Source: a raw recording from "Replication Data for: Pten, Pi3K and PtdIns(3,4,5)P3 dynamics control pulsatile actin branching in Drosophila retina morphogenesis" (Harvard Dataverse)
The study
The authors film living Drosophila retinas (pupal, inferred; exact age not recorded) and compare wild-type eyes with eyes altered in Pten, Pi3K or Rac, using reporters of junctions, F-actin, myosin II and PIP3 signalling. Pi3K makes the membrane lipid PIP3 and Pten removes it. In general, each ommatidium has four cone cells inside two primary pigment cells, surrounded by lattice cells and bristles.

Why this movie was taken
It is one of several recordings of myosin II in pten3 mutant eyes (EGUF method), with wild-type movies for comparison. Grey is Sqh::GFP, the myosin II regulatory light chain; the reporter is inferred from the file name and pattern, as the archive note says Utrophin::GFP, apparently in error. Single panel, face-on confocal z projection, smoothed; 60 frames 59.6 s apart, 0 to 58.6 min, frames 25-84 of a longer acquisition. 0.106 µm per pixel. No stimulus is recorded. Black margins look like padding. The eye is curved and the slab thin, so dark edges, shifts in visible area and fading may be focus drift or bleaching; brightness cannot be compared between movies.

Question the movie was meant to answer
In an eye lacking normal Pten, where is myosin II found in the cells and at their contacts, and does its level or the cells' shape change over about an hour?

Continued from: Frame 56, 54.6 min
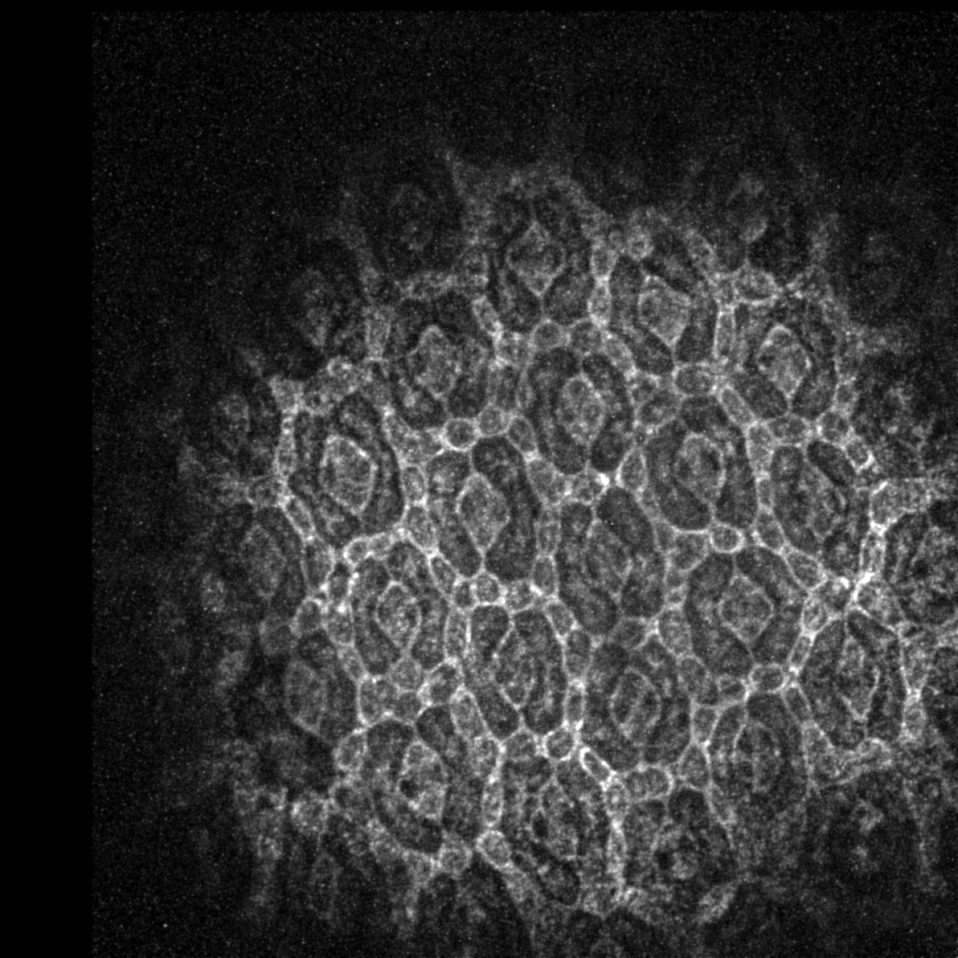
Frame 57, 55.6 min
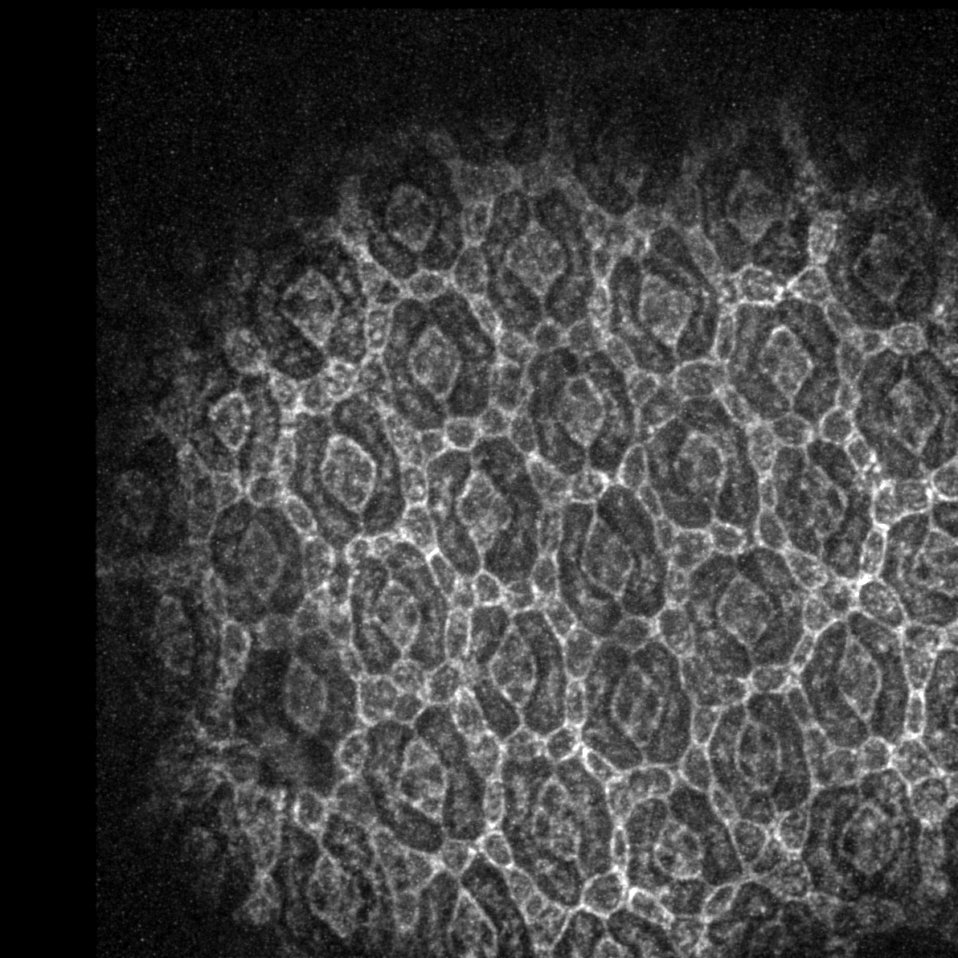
Myosin's layout looks the same across more of the eye, with no sign of a tissue-wide contraction. Within one minute, ommatidia around the whole margin become brighter and sharper together, while signal in the centre rises by only a percent or two and ommatidia there hold their positions. Such a simultaneous gain is best explained by the focal slab returning to the curved apical surface, not by new myosin recruitment. The refocus restores just under half of the visible area lost since the start, so focus explains much of the peripheral fading but not demonstrably all of it. The centre stays about 10% dimmer than at the start, which bleaching, focus or a slow loss of myosin could each produce.

The newly visible ommatidia share the same organisation: speckled, outlined cone clusters, myosin-poor primary cells, and myosin-rich borders around rounded, unevenly sized lattice cells. The irregular lattice is thus not confined to the centre.

One strong lattice meeting point persists through the refocus, so it is probably a genuine accumulation. The oval lattice cell's bright perimeter weakens, and the myosin-poor cone spots become less distinct. Similarly, one primary cell end becomes more speckled beside its lattice neighbour. Across this focal jump, I would not assign these changes to contraction.

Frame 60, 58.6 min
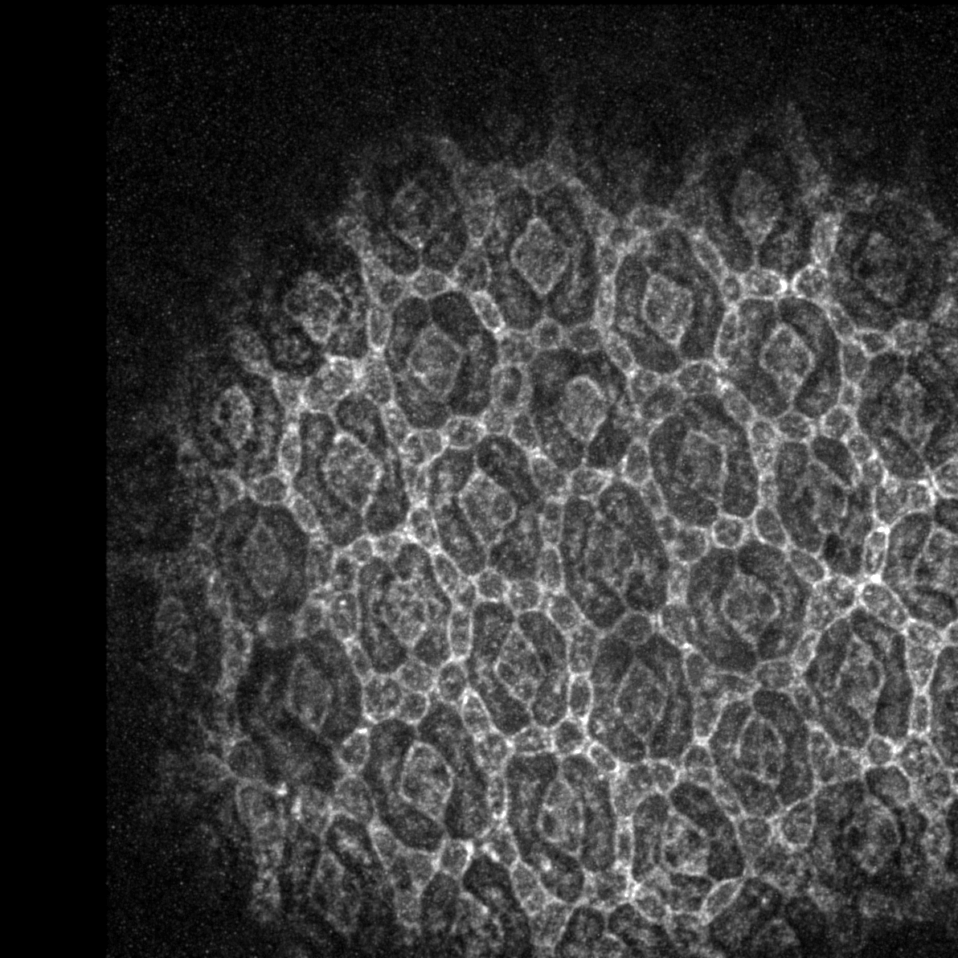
Primary cells still gain and lose bands of apical myosin independently as the recording ends. In one central ommatidium, the cone cluster reaches almost to the lattice at 55.6 min, splitting one primary cell's myosin-poor apex. By 58.6 min that apex runs continuously around a narrower cluster, perhaps because a local band has dispersed. Its neighbour does the opposite: from 57.6 min a rounded, bordered compartment occupies one primary-cell tip, while the cone outline blurs and the primary apices become more speckled, perhaps partly from focus. Another cone cluster changes from irregular to a smooth, evenly outlined polygon.

One flattened lattice cell rounds up by 57.6 min and stays round, suggesting its contact tensions have evened out, while another's ring of myosin breaks into spots. Over the hour, this Pten-mutant tissue keeps myosin concentrated at lattice contacts and turning over locally. Minute-scale shape changes mostly reverse, but a slow change does not: cone clusters end about 15% larger in apical area and traced ommatidia about 8% larger on average, without clear lattice ordering. Whether the pulses or this growth are unusual needs wild-type eyes of matched age.

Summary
This retinal epithelium shapes its apical surface through actomyosin tension balanced across adhesive contacts. Myosin II, reported by Sqh::GFP, concentrates where small lattice cells meet, outlines cone clusters and speckles cone and lattice apices, but stays sparse on average in primary cells (0.0 min). Over the hour the ommatidia keep their arrangement while myosin turns over locally. Lattice accumulations weaken or break up within minutes at some sites and last much longer at others. One group of lattice cells gathers myosin across its apices by 23.8 min and loses much of it by 31.8 min. Primary apices are crossed by short-lived myosin bands that mark off compartments and then disperse (15.9 to 31.8 min, again at 39.7 and 58.6 min). Cone outlines fluctuate over a minute or two, and these local changes are not coordinated across the eye. Beneath them runs a slow trend: cone clusters enlarge by about 15% over the hour, and traced ommatidia by about 8%. One pair of lattice cells parts, with myosin on both facing edges (46.7 to 47.7 min). Peripheral fading is partly reversed at 55.6 min, pointing to focus for much of it. The lattice is irregular throughout, with no clear ordering.

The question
The movie answers partly. Location is clear: without normal Pten, myosin II is highest at lattice borders and meeting points, lines cone clusters, forms a finer medial speckle, and is low in primary cells apart from transient bands (0.0, 39.7 and 58.6 min). Shape does change: minute-scale fluctuations mostly reverse, while most cone clusters spread steadily. A change in total level cannot be judged, because focus shifts alter brightness (54.6 versus 55.6 min) and bleaching is not excluded. One wild-type recording from the same dataset shows the same placement, similarly rounded and grouped lattice cells, comparable primary-cell myosin fluctuations and a cone-cluster enlargement of about 13%. None of these features can therefore be attributed to Pten loss here; that needs more eyes of matched age, and PIP3 and Rac activity are not shown.

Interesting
Primary cells repeatedly form myosin bands that bound a compartment (15.9, 23.8, 27.8, 39.7 and 58.6 min). One lasts a single frame, while another recurs beside the same cone corner for about 15 min. They are probably transient apical actomyosin (moderate confidence); across ten ommatidia, high primary myosin did not coincide with a narrower cell, which argues against a simple pinch. A junction marker with myosin, in full z-stacks at shorter intervals, would test this.

A group of neighbouring lattice meeting points toward the side of the eye that stays in view is myosin-rich throughout, while others disperse within minutes. It could be stable tension-bearing vertices or a bristle-associated site; confidence is low to moderate. Laser ablation recoil, photobleaching recovery and a bristle-cell marker would test this.

Some cone cells have myosin-poor centres: near one margin these persist from the start, while in central clusters they flicker between frames. Medial myosin may be sparse there, or the curved apex may dip out of the slab; confidence is low. Deeper stacks with a membrane marker, together with F-actin, would distinguish these.

